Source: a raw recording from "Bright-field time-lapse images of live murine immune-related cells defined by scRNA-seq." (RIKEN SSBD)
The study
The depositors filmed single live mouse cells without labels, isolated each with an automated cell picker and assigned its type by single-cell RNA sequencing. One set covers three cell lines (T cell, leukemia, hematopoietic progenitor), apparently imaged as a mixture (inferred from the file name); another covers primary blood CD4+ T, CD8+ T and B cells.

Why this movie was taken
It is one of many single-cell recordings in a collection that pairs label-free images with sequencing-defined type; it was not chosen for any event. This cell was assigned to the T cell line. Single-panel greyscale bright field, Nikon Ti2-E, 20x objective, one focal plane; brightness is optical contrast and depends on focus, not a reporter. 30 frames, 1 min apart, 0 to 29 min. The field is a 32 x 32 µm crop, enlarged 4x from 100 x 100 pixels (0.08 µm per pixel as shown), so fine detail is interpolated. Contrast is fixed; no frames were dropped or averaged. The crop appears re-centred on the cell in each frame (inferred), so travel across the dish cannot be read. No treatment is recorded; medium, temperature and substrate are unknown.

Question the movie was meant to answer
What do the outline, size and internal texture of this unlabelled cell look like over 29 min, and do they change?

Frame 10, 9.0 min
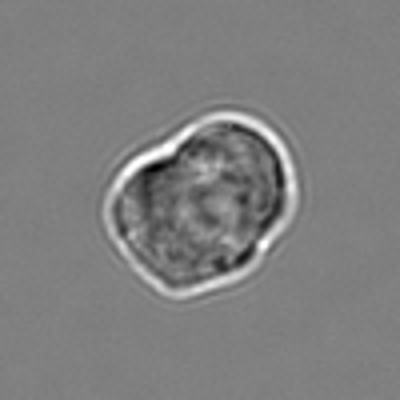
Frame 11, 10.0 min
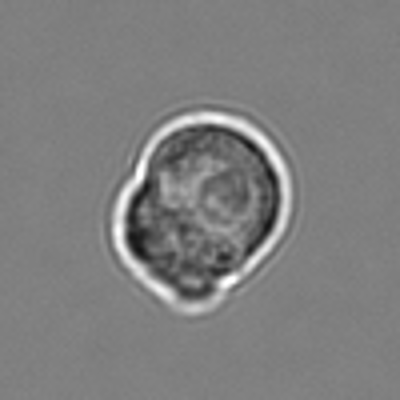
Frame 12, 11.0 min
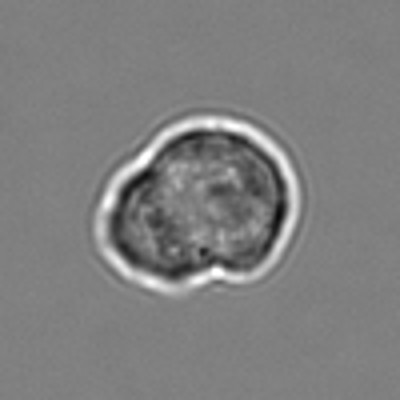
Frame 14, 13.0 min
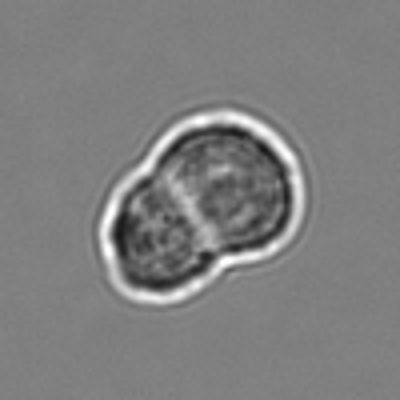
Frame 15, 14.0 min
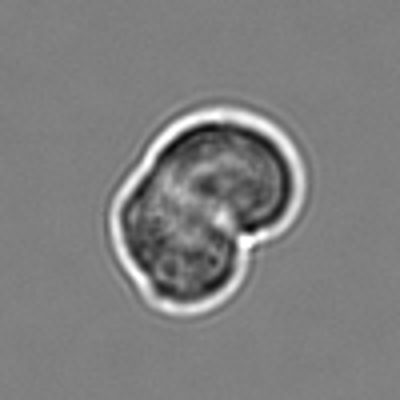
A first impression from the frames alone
The cell re-forms the same lobe axis, lobe identities and cleft flank after fully re-rounding. The frames show a smooth lobe and a granular lobe on one axis, with the sharp cleft on one flank (10-16 min). The cell then re-rounds (17-18 min). From 20 to 26 min, lobes re-form along nearly the same axis in the image, with the granular lobe at the same end and the deep cleft on the same flank. Note 14 called this a polarity reset because the new lobe was far from the lost cap, but it lies roughly at the opposite end of the old axis. Inference: something survives the rounding and biases where the cortex yields. Candidates are nucleus-centrosome position, a lasting cortical asymmetry or an adhesion site. Polarity memory is known in migrating cells, but a shape memory through a nearly circular state in an undirected cell is worth checking. Only one rounding separates the two episodes, so chance is a real alternative.

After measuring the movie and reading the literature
T cell's pinch repeats on the same side
One unlabelled mouse T-line cell pinched into two lobes, became nearly round for two or three frames, then pinched again in a similar direction; this happened once in one cell, and tests of the match do not rule out chance.

Two tests the memory claim needs are missing or unfavourable. Comparison across cells cannot be made: none of five other opened movies has two furrowing episodes separated by rounding. Within this cell, chance is not excluded: 11% of rotations match the two episodes as well as the true orientation (18% time-averaged), and 14% match the 12-minute recurrence. The count is one repeat in one cell; of its two successive transitions, one agrees.

What is seen is real shape change. At 10-16 and 20-26 min the cell is two-lobed, with mean axes of 45 and 28 degrees and a deep furrow on the same lower-right flank, mean 309 and 288 degrees. At 3-8 min the axis was 103 degrees and the furrow lay on the other flank.

The finding's wording needs two corrections. First, the cleft is not a fixed feature. Followed along the lower-right flank it moves about 50 to 100 degrees in each episode, while the upper-right lobe shrinks from 0.67 of the outline to about 0.3. Some frames depart from this sequence (9, 10 and 22 min). Lasting lobe identity is not confirmed: lower-left texture is coarser when split at the furrow (12 of 14 frames), but splitting through the centroid gives 11 of 14 and no consistent direction in the first episode (p 0.146). Second, loss of polarity is not shown. A cap marks the upper right at 17 min and a ruffled edge the lower left at 19 min.

The background pattern recovered the crop's path. Mean centroids of the episodes lie 5.9 um apart, 0.4 of a diameter, which argues against one small adhesion site. The main displacement came during rounding, not lobing, and drift cannot be excluded without a neighbour.

No averaging or repeated frame made the pattern. A single plane, however, cannot separate furrow travel from rolling, and a lobed cell seen end-on could look round.

My preferred reading is persistent front-rear bias across successive strokes of an amoeboid shape cycle (about 45%), with chance close behind (38%). Cause and mechanism are untested. The nearest work opened is PMC12148041: belt-like actin waves travel to the rear of swimming fly cells, elongate or round them, and recur on the same side or at random. T cell shape cycles (PMC9090490) and directional memory in neutrophil-like cells (PMC8595366) are also published. What remains new is one slow same-side repeat in one mouse T-line cell. The deciding test is furrow angle before and after rounding in many cells, filmed faster in several planes with myosin and centrosome labels.

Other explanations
(1) Chance alignment of independently oriented furrows, 0.38. For: 11-18% rotation results, 1 of 2 transitions. Against: a time-ordered sweep repeats, best r 0.70 at -20 deg; but that is a post hoc maximum. 
(2) External flow or stage tilt, 0.08. For: three other cells (plates 14, 5, 10) have net movement down the image. Against: one T cell moved up-left and one leukemia cell stayed within about 1 um, on other plates; no neighbour in this dish can be checked. 
(3) Fixed adhesion site, 0.05. Against: episode centroids 5.9 um apart and furrow tips shifted likewise. A broad or moving contact is not excluded. 
(4) Internal anchor giving true memory through an apolar state: a sub-case of the best reading. An apolar state is not demonstrated (cap at 17 min, ruffled edge at 19 min), and interior texture cannot be followed across rounding (most peaks below the null 95th percentile 0.32). 
(5) Imaging or processing, 0.04. No projection, averaging or dropped frames: single plane, minimum consecutive-frame difference 7.0 against median 9.0, so no repeated frame. Re-centring removes travel but not angle. A single plane cannot tell in-plane furrow travel from whole-cell rolling, so rolling could produce the apparent sweep and the apparent rounding (a lobed cell seen end-on). Cytokinesis is unlikely because the furrow relaxes fully.

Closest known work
NEAREST: PMC12148041 (opened), Drosophila fat body cells: contractile actin waves, some a belt-like compression moving peristaltically to the rear, causing elongation or rounding; consecutive waves may form on the same side or in seemingly random places. Same: travelling belt, elongation and rounding, both same-side and random repeats. Differs: giant insect cells, labelled actin, waves a few minutes apart against about 10-12 min here. 
PMC9090490 (opened): mouse cytotoxic T cells in collagen, shape cycle about 100 s with a retained uropod. Differs: 3D, faster, no near-round state described in the passages read. 
PMC8595366 (opened): neutrophil-like cells revert to original polarity after a transient stimulus; cites earlier directional memory. Differs: stimulus, channels. 
PMC8982894 (opened): periodic cortical contraction waves round mouse blastomeres, 80-150 s. Differs: cell type, period. 
PMC2808253 (opened): T cells need microtubules for a stable uropod and persistence. 
LEFT AS NEW: only one slow (10-12 min) same-side repeat in one mouse T-line cell.

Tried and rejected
Narrowest-chord neck finding failed, snapping to its limit; pairing opposite concavities replaced it but mis-assigns 9 min (share 0.38, out of sequence) and near-round 17 and 19 min. Texture dipole noisy; fixed-split texture went against lobe identity in episode one. Halo dipole rejected as a polarity measure. Interior rotation tracking mostly below its null. Substrate-fixed ring not supported. My first draft said lower-left texture 'stands', the shift was half a diameter and all three furrows travel up against net motion; the first fails a control, the second is 0.4, and the third rests on chosen windows that omit 3, 4 and 9 min, so I withdraw it. One frame (25 min) mis-segmented in a check and corrected in a check. Searches for classical lymphoblast constriction-ring work found nothing relevant.

